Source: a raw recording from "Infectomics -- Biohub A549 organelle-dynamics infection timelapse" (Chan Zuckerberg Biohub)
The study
Live A549 human lung adenocarcinoma cells carrying fluorescent reporters were imaged in 3D over time on Mantis, a correlative label-free and light-sheet microscope. The collection compares uninfected, Zika-infected and Dengue-infected cells, with 81 fields for each condition with this marker.

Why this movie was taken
It is one of many fields from well B4 (Zika virus, MOI 5), not chosen for what it shows, and it may be uneventful. Left panel: fluorescence, green = CAAX-mScarlet (plasma membrane), magenta = H2B-IFP (nucleus). Right panel: label-free phase of the same field, one plane. There are 11 frames, 120 min apart, from 5 h to 25 h after infection (taking the archive's 'hours post perturbation' as the first frame); 0.260 µm per pixel. No channel reports which cells are infected. Fluorescence is a projection that may not span the cells' whole depth, shown at gamma 0.7 with fixed contrast; the brightest parts can saturate. Bleaching, drift and focus are uncorrected. With 2 h between frames, fast events are missed. Fields of one well can overlap, so they are not independent replicates.

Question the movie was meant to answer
What, if anything, changes in the shape, number, position, membrane and nuclei of cells in a Zika-exposed well between 5 h and 25 h, and how does this compare with the uninfected and Dengue wells?

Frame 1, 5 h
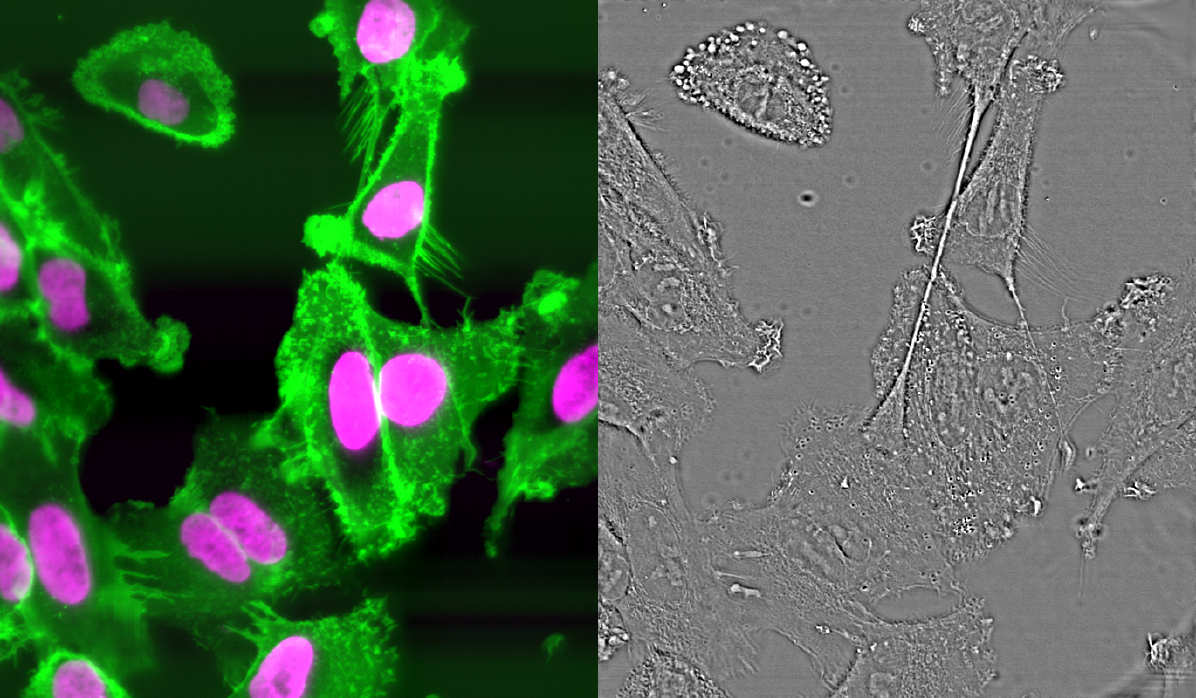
These are A549 cells, a lung epithelial tumour line that spreads flat, crawls and divides while keeping loose contacts with its neighbours. CAAX-mScarlet is anchored in the inner face of the plasma membrane by its lipid tail, so it outlines ruffles, protrusions and cell borders; H2B-IFP is built into chromatin and reports nuclear shape, division and death. In other work, Zika virus enters by endocytosis and copies its RNA on remodelled ER membranes beside the nucleus, with new virions typically appearing within about a day. The experiment asks whether that hidden cytoplasmic programme eventually alters cell shape, adhesion or survival; nothing here identifies which cells are infected.

At 5 h the cells look viable and adherent. Most have smooth, oval interphase nuclei, with no condensed mitotic chromosomes or fragmented chromatin. They form a subconfluent patch with open substrate to move into. Several carry ruffled, membrane-rich lobes at their tips, while the upper cells bear parallel fine fibres, probably retraction fibres left as edges withdrew, and a long taut process reaches down to the central pair. Membrane separates that pair's closely apposed nuclei, suggesting two abutting cells, perhaps recent sisters. One isolated cell has a knobbly, vesicle-studded margin and weaker H2B signal; with no earlier frame, stress, active ruffling or ordinary variation could explain it.

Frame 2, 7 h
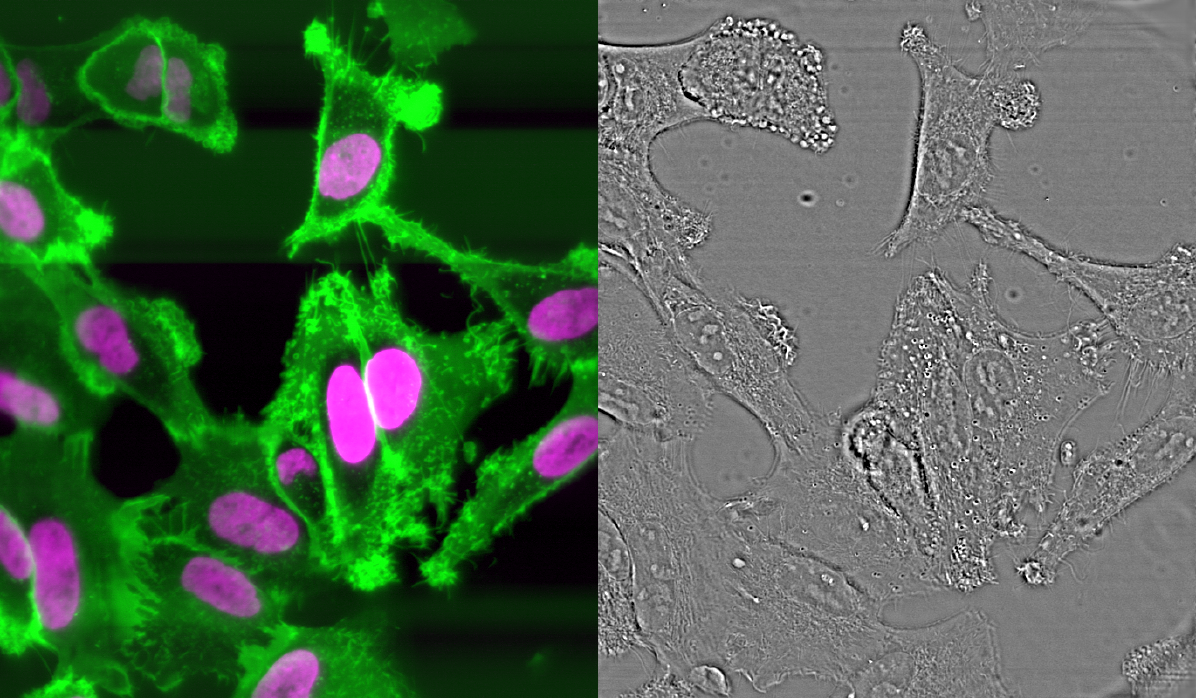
Migration dominates this interval, with probable division. The formerly isolated cell now contains two slim, weakly H2B-labelled nuclei with a CAAX-mScarlet boundary between them. It probably divided within the 2 h gap, although no mitotic figure was caught and a neighbour could have moved in. Its knobbly margin persists, which makes early death a weaker explanation for that look.

The lower apposed nuclei have separated, as separate crawling cells would, whereas the central pair remains pressed together. On the left, cells advance behind ruffled lobes into the open substrate, and the upper cells rearrange their contacts.

The long taut process has gone. Near its former foot, a small, high-contrast cell with a crescent-shaped nucleus lies against the central pair. It may have squeezed in or drawn itself along that process; early engulfment or nuclear collapse is also possible. Elsewhere nuclei remain smooth, so nothing here points to Zika-induced injury.

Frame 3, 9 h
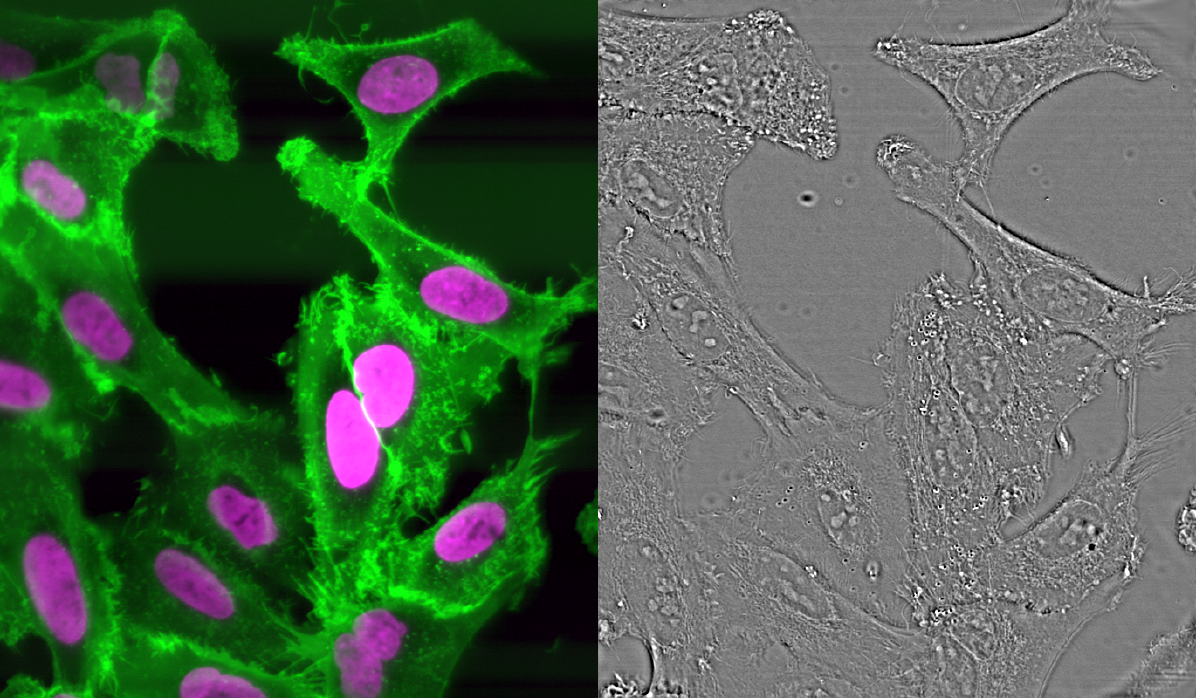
Crawling and contact remodelling still dominate. The lower-right cell swings toward the central pair and spreads against it with a broad, ruffled front, trailing retraction fibres and a thin membrane tether to its upper neighbour. That neighbour moves inward too, extending a blunt ruffled lobe, while the uppermost cell advances away and stretches a narrow tail back to it. Actin-driven protrusion, adhesion and rear contraction probably set these shapes.

The central pair stays joined while its nuclei slide along the CAAX-mScarlet boundary. The right nucleus is now notched where they press together, probably from compression.

The small crescent-nucleus cell is no longer recognisable. Both nuclei beside it at 7 h are still there, one now wrinkled, so neither needs to be the missing cell. Two lobed, closely pressed nuclei are new below the pair; each carries clearly more H2B than the crescent nucleus did, so they look more like recent sisters or overlapping cells that moved into view. The small cell may have crawled off or left the imaged depth; loss is possible, but no chromatin fragments mark its death. The weakly H2B-labelled nuclei remain on either side of their membrane boundary, supporting two cells, and their margin looks less knobbly, which weakens sustained stress. No Zika-specific damage is evident.

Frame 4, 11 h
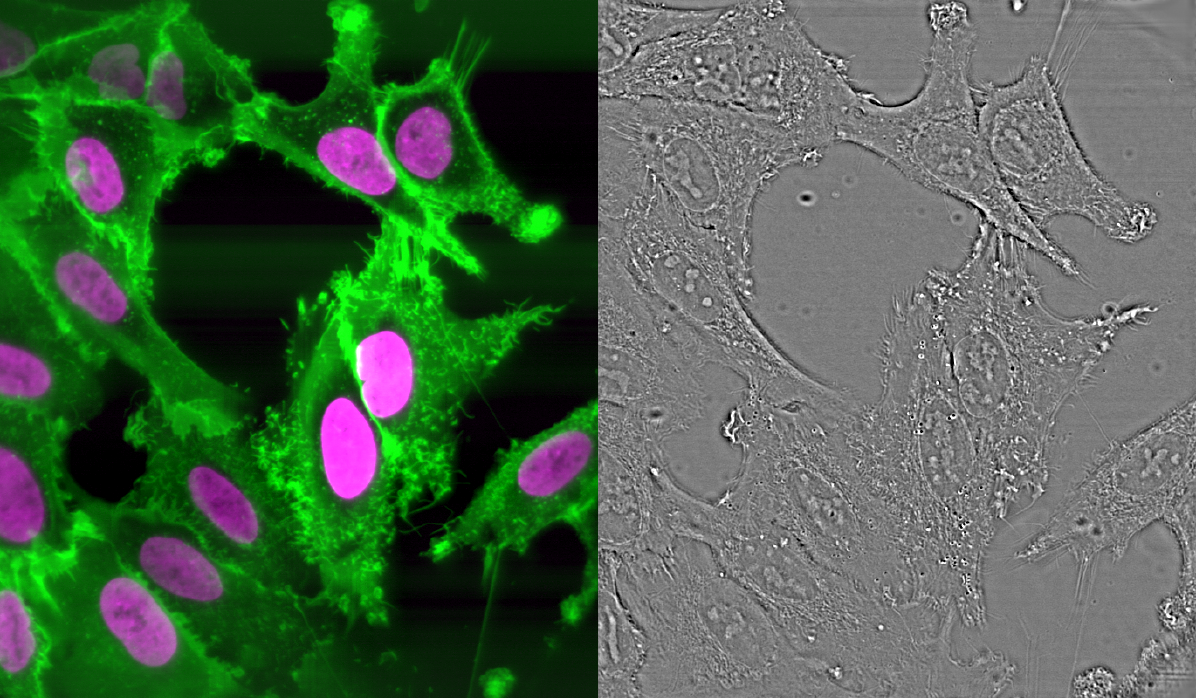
The cells are exchanging contacts, breaking some and forming others within 2 h. The fastest crawler is the upper neighbour of the central pair: it has pulled away from the pair and its nucleus has travelled about 45 µm, following the blunt lobe it held out at 9 h. It now abuts the former uppermost cell along a shared border and reaches the left-hand group, and its stronger H2B signal travels with it, which supports the identification. Parallel CAAX-mScarlet strands, probably residual adhesions under tension, still link its trailing tail to the right central cell, which extends a pointed, filopodia-tipped protrusion into the freed space.

The lower-right cell has reversed: it has peeled off the central pair and crawled outward, leaving retraction fibres and a hair-thin membrane strand across the gap.

The central nuclei have slid further apart along their border, but the right one keeps its notch, so direct nuclear compression alone no longer explains it; border pressure or a lasting envelope fold could. The lower wrinkled nucleus is now smooth, so its deformation was probably mechanical and reversible. The lobed nuclei have gone from view, fate unknown. No mitosis or chromatin fragmentation is visible, and this motility needs no viral explanation.

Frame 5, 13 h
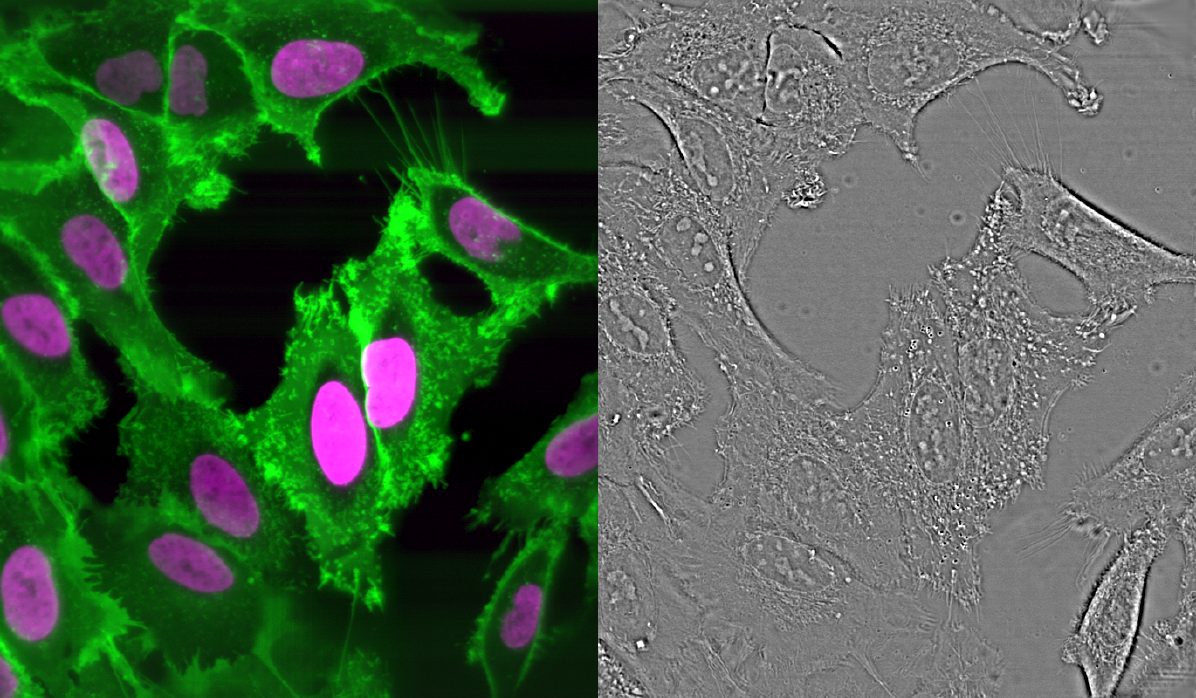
The short-lived contact between the two upper cells has broken, and their nuclei have moved about 26 µm each in opposite directions. The left cell joins the upper group, while the right one crawls toward the central pair, trailing a fan of CAAX-mScarlet retraction fibres. Rear adhesions probably held while the body contracted forward. The right central cell now meets it along two arms enclosing a small gap; its pointed protrusion probably made the lower contact.

The migrating cell's nucleus, oval at 11 h, is deeply indented, with CAAX-positive puncta beside the cleft. The indentation could come from migration forces or a crowded centrosome-Golgi region. In infected A549 cells Zika replication vesicles also cluster on one side of the nucleus, at the microtubule-organizing centre (PMC13288479), and might press on it, but one indented nucleus cannot identify infection.

The right central nucleus keeps its notch although the pair has slid partly back together, favouring a lasting fold or border pressure. A slim, high-contrast cell with a small, weakly labelled nucleus appears at lower right, probably having crawled in. No mitosis or chromatin fragmentation is visible.

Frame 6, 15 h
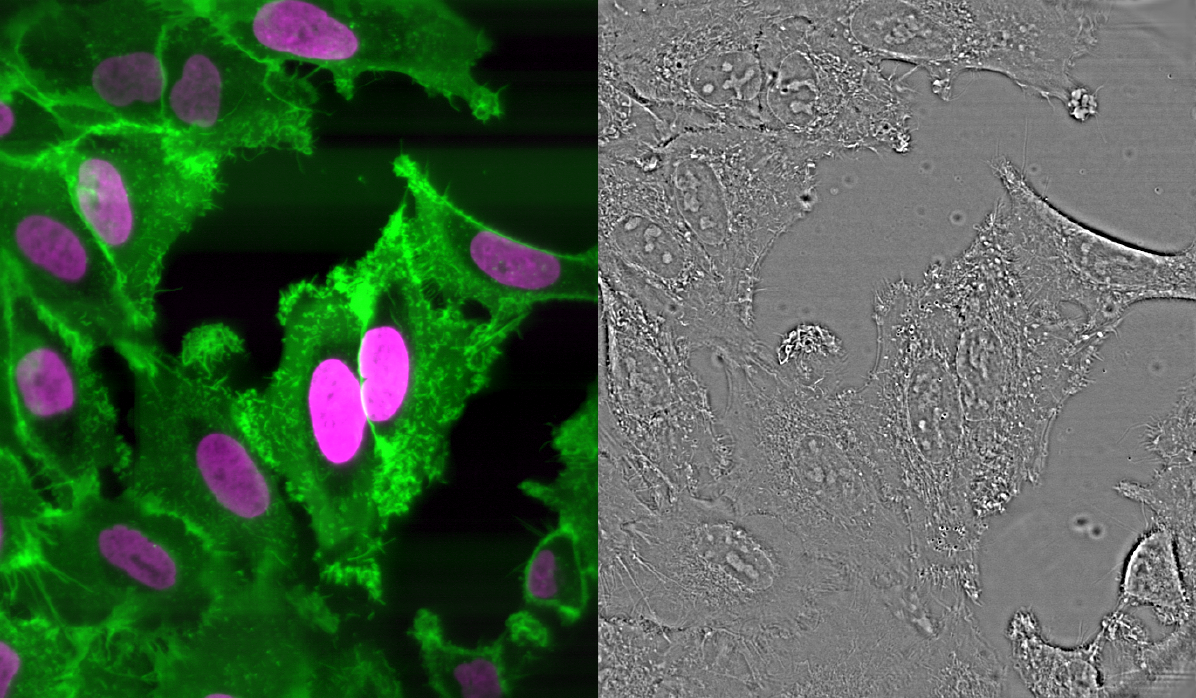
The migrating cell has consolidated its contact with the right central cell: membrane and fine bridging protrusions fill most of the gap their two arms enclosed, and the retraction fibres are gone. Its free upper edge is now a smooth, taut arc between two anchored ends, the shape expected of a contractile actin bundle, although actin is unlabelled. Its nucleus has relaxed from deeply indented to a smooth oval alongside that edge, so the cleft was reversible. That favours migration forces over a lasting viral compartment.

The central nuclei now press together, and the right one keeps its notch through this sliding. On the left, cells push a filopodia-fringed front into the open space, and the neighbour below raises a rounded, ruffled lobe.

At lower right, two compact, high-contrast cells with small, weakly labelled nuclei lie where one slim cell was. Division in the gap is possible, but so is a second cell crawling in. No mitotic figure or chromatin fragmentation is visible.

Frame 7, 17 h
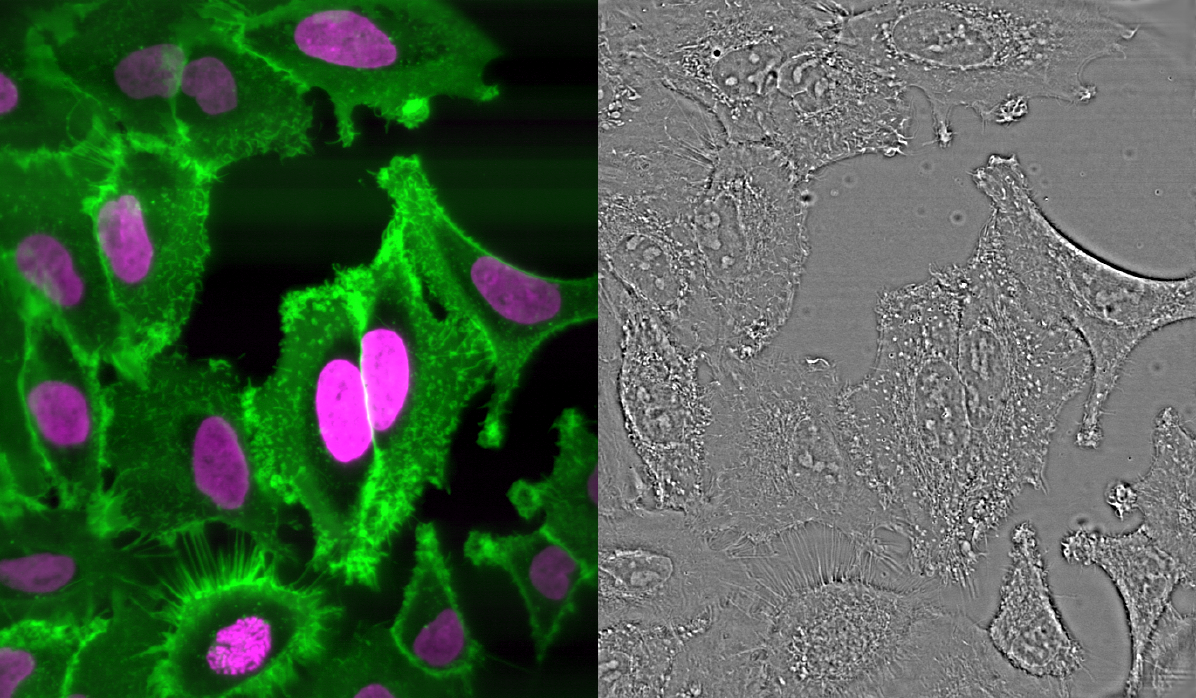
A cell at the bottom of the field is entering mitosis, the clearest division stage seen so far. Its H2B signal has become brighter and breaks into coarse clumps within a still-oval outline, and the phase image shows granular texture without distinct nucleoli, as expected of condensing chromosomes in prophase. Its margin is drawing in, leaving radial CAAX-mScarlet retraction fibres that probably keep it anchored as it rounds. Early apoptotic condensation is less likely, since there is no blebbing or nuclear fragmentation. Cell-cycle progression therefore continues here, though this cell's infection status is unknown.

The right central nucleus has lost its notch and lies smoothly along the shared border, so the indentation was long-lived but reversible, not a permanent fold. The migrating cell keeps its taut arc and upper contact but has withdrawn its lower arm into a knob-tipped process. The left neighbour has lost its rounded ruffled lobe. At lower right, the compact cells have become elongated or triangular with narrow protrusions, consistent with spreading and crawling.

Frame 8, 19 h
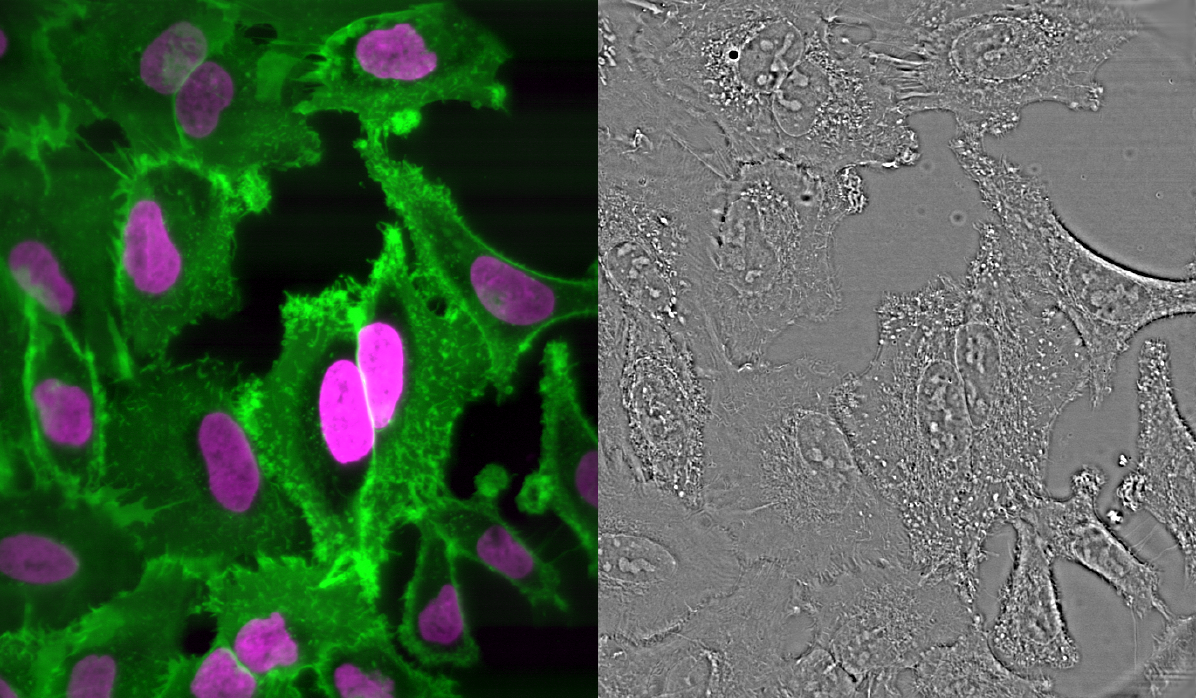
The prophase cell has completed nuclear division. In its place are two nuclei with decondensed H2B, separated by a CAAX-mScarlet boundary that shows a new plasma membrane has formed between the sisters. Metaphase, anaphase and furrowing all fell within the 2 h gap. The daughters' lobed nuclei are typical of early G1, when the envelope has re-formed around chromosomes not yet evened out, so their shape needs no viral explanation. They have already respread, replacing the mother's radial retraction fibres with a broad, spiky lamella that meets the foot of the central pair. Mitosis thus works in this Zika-exposed well, although this cell may be uninfected.

The migrating cell has extended its upper arm to the uppermost cell, bridging the upper group and central pair, while its knob-tipped lower process has retracted. The uppermost cell's nucleus has become indented, probably under migration forces. One compact lower-right cell has crawled against the central pair, with a rounded CAAX-positive protrusion at its rear or flank, but its nucleus remains intact.

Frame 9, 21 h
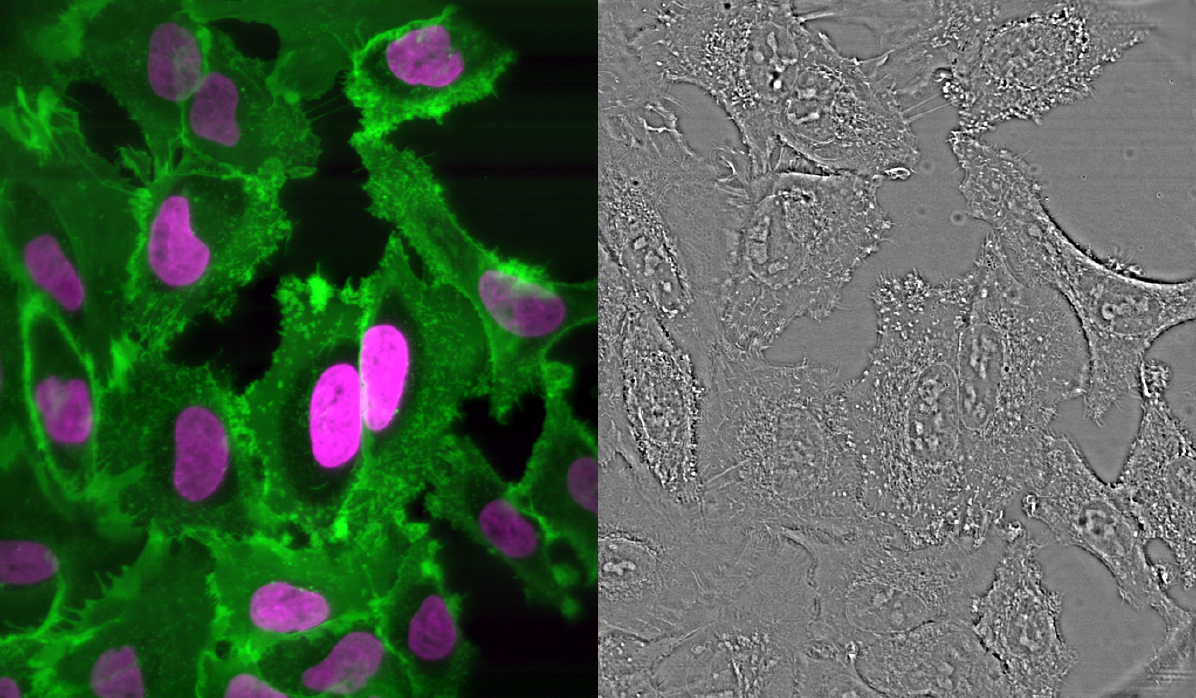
Daughter re-entry into interphase and contact exchange dominate this interval. Where the lobed daughter nuclei lay, the nearest nucleus is now a smooth oval. It is probably the upper daughter, its envelope filling out as early G1 chromatin evens out, which supports a normal post-mitotic origin for the lobes. The other daughter is harder to follow among the nuclei at the bottom edge.

The uppermost cell has pulled away from the upper group, leaving thin CAAX-mScarlet strands across the gap, but keeps its link to the migrating cell. The migrating cell now raises ruffles over part of its taut arc, suggesting local actin protrusion against that tension, and pushes its lower process back out along the right central cell.

At lower right, the rounded CAAX-positive protrusion has gone without nuclear damage, and its cell now touches the right-edge cell. The upper-left cell's nucleus has become bean-shaped, deepening a shallow dent already present at 19 h, while its H2B content hardly changes, so this is a change of shape rather than of DNA content. A granular zone lies in the hollow, as a crowded centrosome-Golgi region would; migration forces or a viral compartment gathered there are also possible. No cell death is visible.

